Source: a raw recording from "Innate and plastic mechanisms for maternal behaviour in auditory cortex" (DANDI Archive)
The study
Mouse pups away from the nest emit ultrasonic distress calls, and virgin females can learn to retrieve them while co-housed with a mother and litter. The authors imaged calcium in excitatory or inhibitory neurons of female auditory cortex during pure tones, recorded pup calls and calls morphed in tempo, to ask how much call sensitivity is innate and how experience with pups and oxytocin shape it.

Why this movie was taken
It is one of many recordings across mice, stages and sounds, not chosen for what it shows. This is mouse NV115 (C57BL/6), a pup-naive virgin at baseline, before co-housing. Prototypical pup calls (the most common interval between syllables) were played; sound times are not stored, so no brightness change can be tied to a call. One grey panel shows in vivo two-photon imaging of a calcium indicator (type not recorded) in excitatory neurons; a cell brightens as calcium rises with firing. The clip has 232 frames, 0.256 s apart, 0 to 59.14 s, excerpted from a 1,220-frame recording. It is a running mean of 3 frames (0.8 s), which blurs fast events, with 0.6 px smoothing, fixed contrast (gamma 0.7) and 1.5-fold enlargement. Motion and bleaching are uncorrected; scale is unknown, and the picture may be rotated or mirrored.

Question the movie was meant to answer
In a pup-naive female, which excitatory neurons, if any, change calcium during a session of prototypical pup calls, and how?

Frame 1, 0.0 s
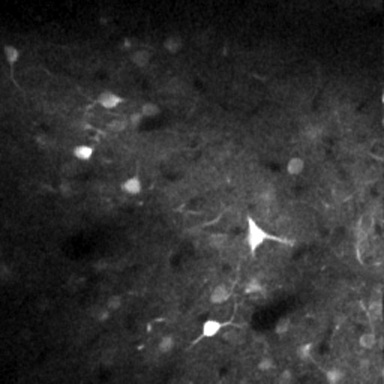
The auditory cortex of a pup-naive female is seen here as a thin optical slice through excitatory neurons: scattered cell bodies, stretches of dendrite, and a faint haze of neuropil, the mesh of fine processes between them. When such a neuron fires, voltage-gated channels admit calcium, which binds the indicator and brightens the cell. Pumps and buffers then clear it, over about a second after brief firing and longer after a burst. Sound input reaches these cells through thalamic and local cortical synapses, while inhibitory neurons, not reported here, limit how many fire. The recording asks which of them respond to prototypical pup calls before any maternal experience.

At this moment the cells differ widely in brightness. An angular soma with a thick dendrite and a rounder neuron with several processes saturate the display, a soma in the left group partly does, a few others are moderately bright, and many are barely above the neuropil. One frame cannot separate recent firing from indicator load. The brightest cells show no dark nucleus; in other cortical imaging, nuclear filling accompanies heavy GCaMP6 expression and slower decays (PMC4846379). Their processes glow too, however, so they may equally have been caught just after firing. Saturation could hide further rises in them. Dark elongated gaps are probably blood vessels, and small dark round spots are probably unlabelled somata. Dim cells have the most room to brighten.

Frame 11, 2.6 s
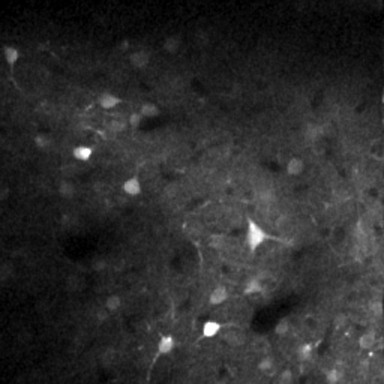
A neuron left of the rounder one probably fires. Its soma doubles in brightness between about 1.5 and 2.6 s, and thin dendrites running up and down from it light with it. Spikes that open calcium channels in the soma and invade the dendrites would do this. The plane reaching more of the cell could look similar, but the vessels, the small dark unlabelled profiles and the quiet somata keep their outlines, so a change of depth is not needed.

The neurons that began bright are probably clearing calcium. The angular soma dims and its thick dendrite fades faster, losing over 40% by 2.6 s. The rounder neuron loses its long branch and most of its opposite process while its soma stays at the display limit. Thin dendrites have more membrane per volume than a soma, so calcium should leave them first. The isolated soma to the right of the left group and the pointed upper-left soma also dim. Starting brightness therefore reflected recent activity as well as expression. Other thin dendrites light briefly to the left of the angular soma, perhaps belonging to neurons outside the slice. Without sound times, no rise can be assigned to a call.

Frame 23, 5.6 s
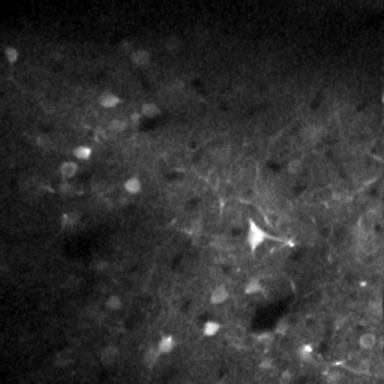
Several neurons probably fire one after another. The soma beneath the large vessel brightens more than twofold between about 4 and 5 s, together with processes at its sides and a long thin dendrite following the vessel, which fades again by 5.6 s. Soma and dendrites lighting together fit calcium entering one firing neuron. On the left, thin processes flash around 4.9 s, and then a ring-shaped soma doubles in brightness between 4.9 and 5.6 s. Its darker center is probably a nucleus excluding the indicator, so a ring is what a firing cytoplasm should look like.

An upper soma makes a brief rise peaking near 3.3 s. The soma left of the rounder neuron peaks at about the same time, and its long processes then fade before the cell body does, as expected when calcium clears first from thin processes. The rounder neuron keeps dimming. The angular soma recovers only slightly, while a spot at the end of its thick dendrite more than doubles from about 4.1 s; that could be local calcium or another neuron's process crossing there. Vessels and unlabelled profiles hold their form throughout, so these staggered changes are better explained by activity than by a moving plane. None can be assigned to a call.

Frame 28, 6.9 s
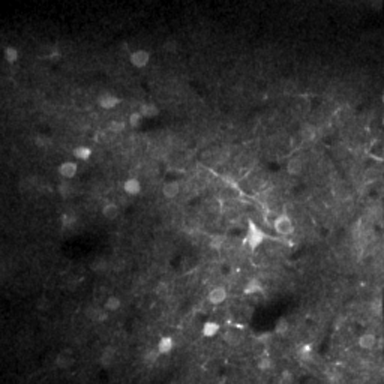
A ring-shaped neuron beside the angular neuron's thick dendrite probably fires. It brightens about twofold between 5.6 and 6.7 s and gains a thin upward process, while a branched dendrite above lights over the same second. Some of those branches may be its own. The ring form fits an indicator kept out of the nucleus, with calcium rising in the cytoplasm around it. The angular soma beside it dims and keeps its place, so its neighbor's rise is not a general brightening.

Other cells join at slightly different times. The ring cell on the left stays bright, two fainter ring somata brighten on the left side, and the bright soma near the lower edge fades from its peak at 5.6 s. The neuropil through the field brightens by about a tenth, which points to many fine processes becoming active together, although scattered light from the bright cells contributes. The large vessel and the dark unlabelled profiles do not change. A depth shift would have to swap processes while leaving those alone, so firing is the better account. Whether this stronger period of activity follows a call cannot be told.

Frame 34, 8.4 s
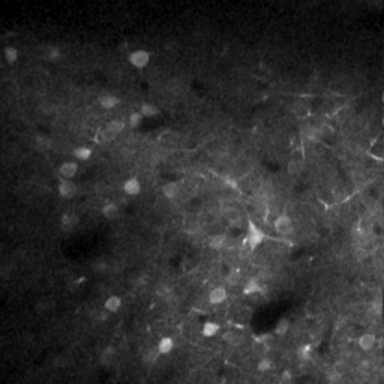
The neurons that fired a second earlier are probably clearing calcium while others start. The ring-shaped soma beside the angular neuron dims by about a quarter from 6.9 to 8.4 s, and its upward process and the long branched dendrite above fade with it, as expected when pumps empty a soma and thin branches. The brighter neuropil falls back at the same time.

Meanwhile an upper ring-shaped soma doubles between about 6.7 and 8.2 s. A forked dendrite to the right of the angular neuron appears by 8.2 s and sharpens, although no soma for it is visible; probably its cell body lies outside the slice. On the left, a soma below the earlier ring cell begins to rise, and the low, isolated soma starts to brighten from near the background. Two adjoining somata above the pair show only a weak change.

The large vessels, dark unlabelled profiles and silent somata stay as they were, so this exchange of lit processes is better read as activity passing from some neurons to others. A small depth change cannot be excluded. No rise can be matched to a call.

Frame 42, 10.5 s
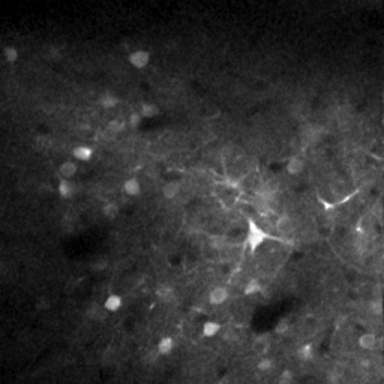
Several neurons probably fire within about two seconds, the angular neuron most clearly. Its soma dims until about 9.5 s, then brightens by some 70% between 9.7 and 10.5 s with almost the same outline, while its thick dendrite, descending dendrite and probably some branches above brighten together. A burst of spikes spreading back into the dendrites, opening calcium channels there, is the likeliest cause.

Others precede or accompany it. A left soma below the ring cell more than doubles from about 8 s to a peak at 9.5 s, with a long process that lights and then fades. The low, isolated soma, very dim before, reaches more than three times its starting level at 10.0 s. The forked dendrite roughly doubles. The filled soma above the left group brightens by about 80% between 9.7 and 10.5 s, while the ring cell beneath it barely changes, so the rise belongs to that cell and not to the whole area. The ring soma beside the angular neuron continues to clear, then turns up slightly.

These rises are close in time without being simultaneous. Shared input, from a sound or from within the cortex, is possible, but no call time is available to test it.

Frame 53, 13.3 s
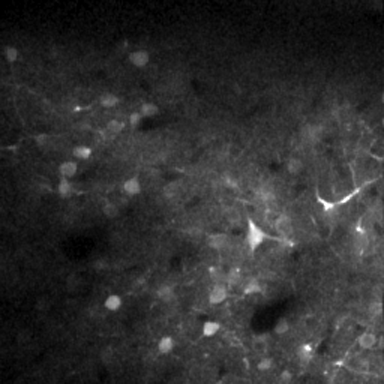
The angular neuron is probably clearing calcium after its burst. Its soma stays near its peak to about 11.5 s, then dims gradually with nearly the same outline, as expected when pumps and buffers remove calcium. The descending dendrite and the branches above fade sooner than the soma, again as thin processes should. Small bright spots left beside the descending dendrite are probably processes running along the optical axis.

The filled soma on the left and the low, isolated soma fall steadily in the same way, each after its rapid rise, which supports firing in both. The ring cell beneath the filled soma now makes its own rise, by about half, to a peak near 12.3 s and then dims, so calcium entry is likelier than a change of section. The rounder neuron also brightens briefly, peaking near 12 s.

To the right, the forked dendrite brightens a second time from 12.0 s, before it had returned to baseline, as repeated firing would produce. A bright soma near the lower edge rises from about 12.8 s, and branches appear near it. Vessels and unlabelled profiles are unchanged. The cells peak at different moments, and no call can be assigned.

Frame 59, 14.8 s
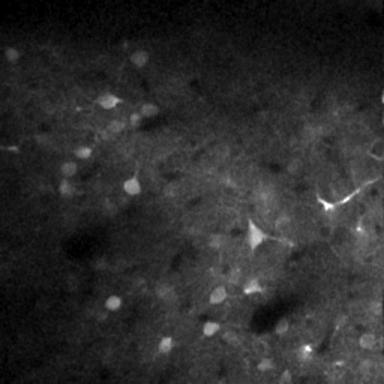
Three other neurons begin to fire while the angular neuron continues to clear. The isolated soma to the right of the left group brightens by about 30% from 14.1 to 14.6 s with the same outline, and its upward dendrite, a faint stub at 13.3 s, becomes distinct. The pointed upper-left soma starts next, from about 14.3 s, and thin processes light on both sides of it. The small angular soma above the large vessel follows from about 14.6 s, brightest along its lower edge. In each case calcium entry during spikes would light soma and nearby dendrite together, and steps of a few tenths of a second separate the three onsets.

The first angular neuron's soma and thick dendrite fade with little change in outline. A decline of more than three seconds is slow for one brief burst, so firing may have continued at a low rate, or heavy calcium loading and a slow indicator may prolong it.

The lower branches and the forked dendrite's side branches dim as that activity clears. The large vessel does not change. The staggered onsets cannot be tied to a call.

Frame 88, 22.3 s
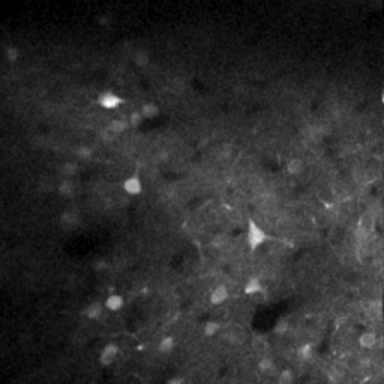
The angular neuron probably fires again. Its soma and thick dendrite brighten from about 15.6 s to near saturation at 17.2 s, stay bright to 18.4 s, then fall most of the way back by 19.7 s with almost the same outline. Rapid calcium entry followed by slower clearance explains this well. The spot at its dendrite's end rises and falls with the soma here.

The pointed upper-left soma fires at least twice: a first rise doubles it to 15.4 s, and before it has cleared a second, from about 17 s, takes it near the display limit, where it stays past 20 s with long processes lit. The small angular soma above the large vessel peaks near 15.6 s, up by most of its resting level, then fades by 19 s. The isolated soma to the right of the left group dims, then brightens by about 80% between 19.7 and 21.0 s with its upward dendrite, its second event. A lower-left soma barely visible before more than doubles over the same interval, and the low, isolated soma brightens from 21.5 s.

The forked dendrite and the left group fade slowly, probably clearing calcium. The neurons peak at different times apart from the pair at 21 s, and none can be tied to a call.

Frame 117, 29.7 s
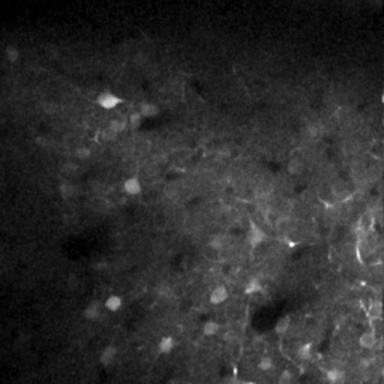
A lower-right neuron is now a strong firing candidate. Its soma and branched dendrites brighten together from about 22.5 s and peak near 25 s at almost three times the starting level, while neighboring somata keep steady outlines. The dendrites fade first; the soma is still bright at 27 s and needs about four seconds to lose half its gain. Spikes invading the dendrites, followed by calcium clearance, explain this well.

The pointed upper-left soma brightens again from about 25.7 s to a peak near 26.6 s, its third event in this recording. A dim soma beside the low, isolated one doubles by 24 s and falls back. The forked dendrite and the curved processes near the right edge light briefly around 29 to 30 s in the positions they occupied before, as dendrites of neurons with somata outside the plane would.

The angular soma dims overall. The spot at the end of its dendrite does not follow it: the spot brightens abruptly after 24.1 s and persists. It is probably another neuron's process crossing there, although calcium confined to that stretch of dendrite is possible. In layer 5 cells of visual cortex, dendritic events without the soma were rare (PMC6974354). No call can be assigned.

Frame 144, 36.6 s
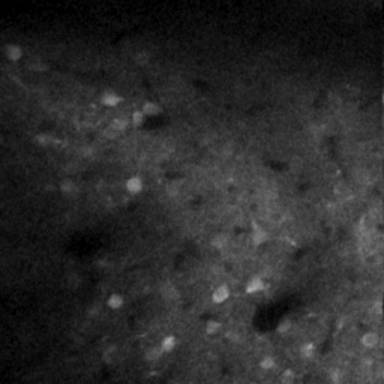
After a last burst of activity the imaged cortex falls quiet. Around 30.3 to 31 s many processes near the angular neuron light, and the far-left soma, an upper soma and the isolated soma beside the left group rise together or nearly so. After that almost no followed soma starts a clear rise until about 35 s. Existing signals decay instead: the pointed upper-left soma, the angular soma and the fine dendrites all dim, and the neuropil loses about a seventh of its brightness. With few new spikes, pumps simply clear what calcium remains.

The tissue also slides sideways from about 34 s, by roughly a fifth of a soma's width at its largest, near the end of the interval, probably from the animal or its brain moving. The vessels, dark profiles and silent somata shift together and keep their form, so this is mainly a lateral displacement; a small depth change may deepen the dimming.

The spot at the end of the angular neuron's dendrite holds until about 32 s, then fades, leaving a faint streak along the dendrite by 35.3 s. The small angular soma above the vessel changes by no more than a tenth. The far upper-left soma begins to brighten at about 36 s. None of these can be related to a call.

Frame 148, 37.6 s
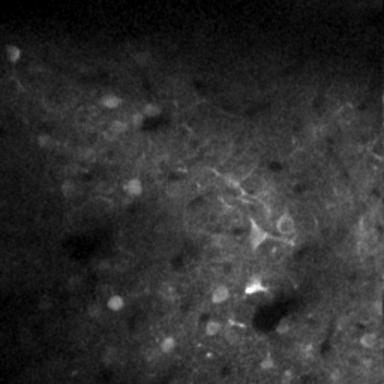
Activity returns across much of the slice within about a second. The small angular soma above the large vessel starts near 36.8 s and saturates along its lower edge. From about 37.1 s the angular neuron brightens with its thick dendrite, the branches above light, and the ring-shaped soma beside that dendrite appears with them. The low, isolated soma starts at about 37.4 s, and the far upper-left soma, already rising, nears its peak. Near-coincident input to several neurons would produce this. The ring soma and its neighboring branches take the form they had near 6.9 s, which supports calcium returning to the same dendrites.

The tissue is sliding back from its sideways displacement at the same time. Movement could bring structures into view, but the vessel and the unlabelled profiles look the same before and after, while the slice fills with processes, so calcium is the better explanation and depth motion at most a contributor. The coincidence is itself interesting: if the mouse moved, movement or arousal could have changed cortical firing. In other mice, auditory cortical activity changes with locomotion and is on average suppressed (PMC10499203). A call could also have been played. The recording does not separate these.

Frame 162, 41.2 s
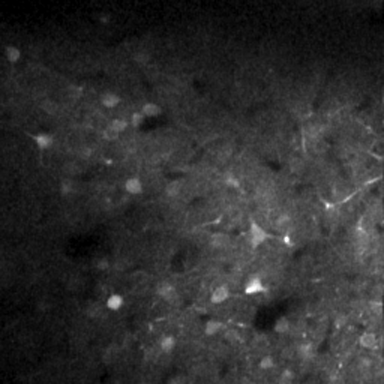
The shared activity breaks up into separate time courses as neurons clear calcium or fire again. The ring-shaped soma beside the angular neuron peaks near 37.9 s and loses half its gain in about two seconds, and the branches above fade piece by piece. The low, isolated soma rises more than twofold, peaking near 39 s, and then decays. The small angular soma above the large vessel peaks near 38.7 s and stays bright, so sustained calcium is plausible, although its brightest edge is clipped. The angular soma changes little after its earlier rise.

New events follow. The far-left soma more than doubles between 39.7 and 41.0 s as thin processes light around it. The forked dendrite to the right of the angular neuron brightens from about 39.5 s, nearly doubling, in the same form it had near 10 s; its soma is probably outside the plane. Short processes to the left of the angular neuron flare at 38.9 s and fade.

A bright spot appears on the angular neuron's dendrite at 39.9 s, but nearer the soma than the earlier one, so it is a different spot and probably another crossing process. The tissue is still displaced slightly sideways, without a clear change of depth. No call can be assigned.

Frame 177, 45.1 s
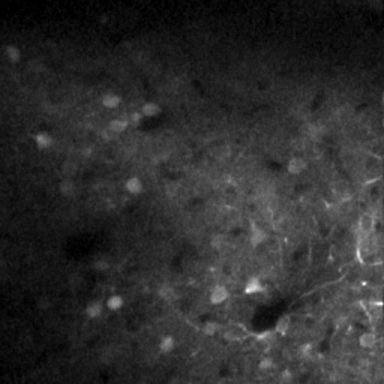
The neuron beneath the large vessel probably fires again. Its soma roughly doubles between 44.3 and 45.1 s and is still rising, while a process along the vessel's lower margin and a long thin dendrite running away to the right light with it. The same soma and dendrite lit together near 5 s, so this is one cell whose dendrites pass close to the vessel, and calcium entering with its spikes explains why they appear together. A small soma at the vessel's margin looks ringed because a lit process now crosses its edge.

Other cells act at their own times. The dim soma beside the low, isolated one rises about twofold by 44.5 s. The curved processes near the right edge brighten sharply between 43.0 and 43.8 s, probably dendrites of a neuron outside the plane, and a soma at upper right starts near 44 s.

The angular neuron, its dendrite and the nearby spot continue to fade, and the small angular soma dims by about a fifth, as calcium clearance would produce. The vessel lumen and unlabelled profiles do not change, so no depth change is needed. No call can be assigned.

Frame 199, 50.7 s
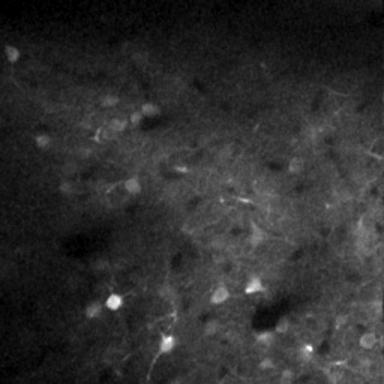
Two lower-left neurons are the strongest firing candidates of this interval. The round, isolated one more than doubles from about 49.2 s to a peak near 50.4 s, close to the display limit, in place and with thin processes lit around it. A second soma, lower and nearer the large vessel, doubles over nearly the same period, and by 50.7 s a descending dendrite and upward branches are lit with it. These have the form they had near 3 s, so calcium has returned to the same dendrites. The dimmer soma beside the round one also rises by about a quarter, peaking near 49.7 s, and the far upper-left soma brightens by more than half at that time. Several onsets thus fall close together, as shared input would produce, but chance could do so too.

Earlier, the neuron beneath the large vessel peaks at 46.1 s, at more than three times its starting level, and its dendrites on both sides of the vessel fade by 47.9 s while its soma loses half its gain in about four seconds. Fast entry and slow clearance, with dendrites first, mark this as firing. A soma near the lower edge rises just after it.

The angular neuron stays dim with its outline intact. No call can be assigned.

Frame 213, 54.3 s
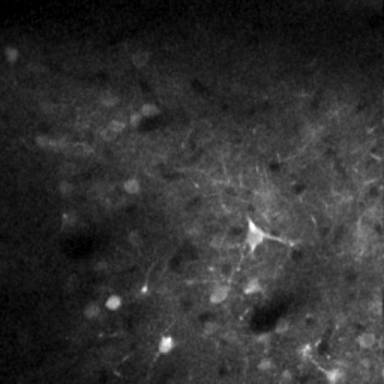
Two neurons probably fire in sequence here. The lower-right neuron lights up between 50.9 and 52.2 s, its soma nearly tripling and its branched dendrites near the display limit with it, then fades gradually. Neighboring somata barely change during that rise, so spike-driven calcium entry spreading into the dendrites fits well. The branches are those that lit near 24 s, so this is the same cell in its second event.

The angular neuron stays dim to about 53.3 s, then more than doubles by 54.3 s, joined by its thick dendrite, a descending dendrite and fine branches above. The lit pattern closely matches its burst near 10.5 s. Coming after a long dimness in the same position, this is its clearest event, and it appears more sharply outlined because its own signal now exceeds the haze around it.

The lower-left neuron nearest the large vessel brightens further to about 52.7 s, so its firing probably continued, and its dendrites then fade. The round one above it loses a third of its brightness. A spot with two thin processes lights near that cell by 54 s. The small angular soma dims slowly. The timing is staggered, and no call can be assigned.

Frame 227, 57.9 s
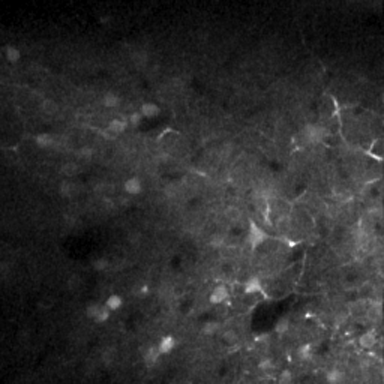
The angular neuron is probably clearing calcium after its burst. Its soma peaks near 54.5 s with left, descending and upper dendrites lit, loses half its gain in about two seconds, and dims only slightly after 56.6 s, keeping its outline. The spot at its dendrite's end first rises and falls with the soma, then brightens again from about 56.5 to 57.3 s while the soma keeps dimming. That second rise needs another source, probably a process of a different neuron crossing there, or calcium confined to that stretch.

Other processes light late in the interval. Branches at upper right brighten from 55.0 s and again to 57.9 s, with no visible soma. From about 57.1 s a thick process emerges from the small angular soma above the large vessel, fine processes outline the vessel's upper margin, and spots brighten near the lower right. The small angular soma itself gains only about a tenth, so these processes may belong to it or to a neighbor overlapping it. Faint somata also emerge beside the round lower-left cell and near the lower one.

The vessel lumen and unlabelled profiles are unchanged, so renewed activity fits better than a move to another depth. No call can be assigned.

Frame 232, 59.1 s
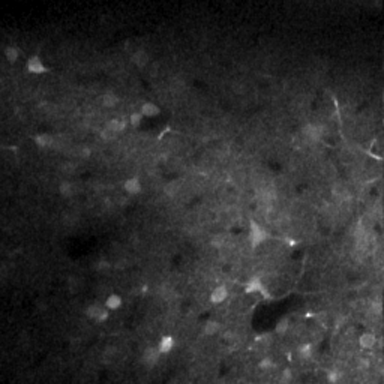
A neuron beside the far upper-left cell probably fires as the clip ends. Its soma, at background level until about 57.9 s, rises nearly fourfold by 59.1 s, steadily over about a second, and a pointed process lights with it. It had shown only a weak rise near 35.8 s. A burst of spikes admitting calcium fits this well, since the cells around it do not change.

Elsewhere activity is clearing. The branches above the angular neuron and those at upper right lose about a third of their brightness between 57.9 and 59.1 s, and the vessel-side processes and the spots near the lower right peak around 58.1 to 58.4 s and begin to fade. These declines start at different moments and run gradually, as clearance would, and not in one step. The fine process along the large vessel still outlines its margin, which makes the lumen look longer, but the dark lumen itself has not extended.

The angular soma holds its dim level, so its burst does not repeat. Across the clip, many neurons in this slice probably fired, mostly at different times, but none can be called pup-call responsive without sound times.

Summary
Excitatory neurons in auditory cortex receive sound input through thalamic and local synapses. Spikes open calcium channels, calcium brightens the indicator, and pumps and buffers then clear it. Here many neurons probably fired, each briefly. Most followed somata rose within about one or two seconds and lost half their gain over roughly one and a half to six seconds, while a few neighbors stayed within about a tenth of their mean. The angular neuron brightened with its dendrites at 9.7-11 s, 15.6-17.2 s and most clearly 53.3-54.5 s. Others fired more than once with the same dendrites: the lower-right neuron (peaks 25 and 52 s), the neuron beneath the large vessel (5 and 46 s) and the lower-left one nearest that vessel (3 and 52 s).

The tissue stayed almost in place. Vessels and unlabelled profiles kept their form, and dendrites lit in nearly the same pattern on each occasion. A sideways slip of about a fifth of a soma's width came between 34 and 43 s. Dendrites that come and go are therefore mostly calcium in active neurons, some with somata outside the plane. Small depth changes cannot be excluded without a calcium-insensitive marker.

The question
The movie shows which neurons change calcium, but not whether any respond to pup calls. Of 28 sampled structures, nearly all somata, 23 had at least one clear rise. The best candidates are the angular neuron, the lower-right neuron, the neuron beneath the vessel, the two lower-left neurons (the round one near 10, 25, 39 and 50 s), the pointed upper-left soma (15, 19, 27 s), the isolated soma (14.6 and 21 s), the small angular soma (15.6 and 38.7 s) and the left-group somata near 6 to 12 s. Their peaks are mostly staggered: at most five onsets fell within a second, no more than chance would give. The neuropil did swell as a whole, near 7, 10.5-12, 31, 39 and 54.5 s, so weaker shared activity is possible. Without sound times or repeated trials aligned to calls, spontaneous firing and call-driven firing look the same. In two other recordings of this mouse, one with tempo-morphed calls, some of the same neurons and dendrites are also active, so activity here is not evidence of selectivity for prototypical calls. Averaging and clipping could hide brief or strong responses.

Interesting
1. Activity nearly stopped from about 31 to 35 s, then returned around 37 s in several neurons just as the tissue slid back from its sideways slip. The animal may have moved, and movement or arousal may have reshaped firing; a call or chance is also possible. Confidence in the sequence is high, in any cause low. Video of the mouse, pupil tracking and sound-free sessions would test this.

2. A spot at the end of the angular neuron's dendrite rose with the soma near 17 and 55 s but without it from 24 to 32 s and near 57 s. A second spot, nearer the soma, lit at 40-43 s. Crossing processes of other neurons are likeliest; local dendritic calcium is possible, though events without the soma were rare in layer 5 cells of visual cortex (PMC6974354). Fast volumetric imaging with a structural label would separate them.

3. Neurons bright at 0.0 s declined over tens of seconds, including the angular neuron, the rounder neuron and one in the left group, while others rose from near background. Uniform bleaching or loss of focus fits poorly. These cells were probably caught after strong firing, with slow indicator decay. The full recording would show how often such periods recur.

4. Processes pass close to the large vessel at 5, 45 and 58 s. The first two light with the soma beneath it, so they are probably that neuron's dendrites; the owner of the third set is uncertain. I am confident of the close apposition in this plane, not of any contact. Vessel dye and a z-stack would decide.

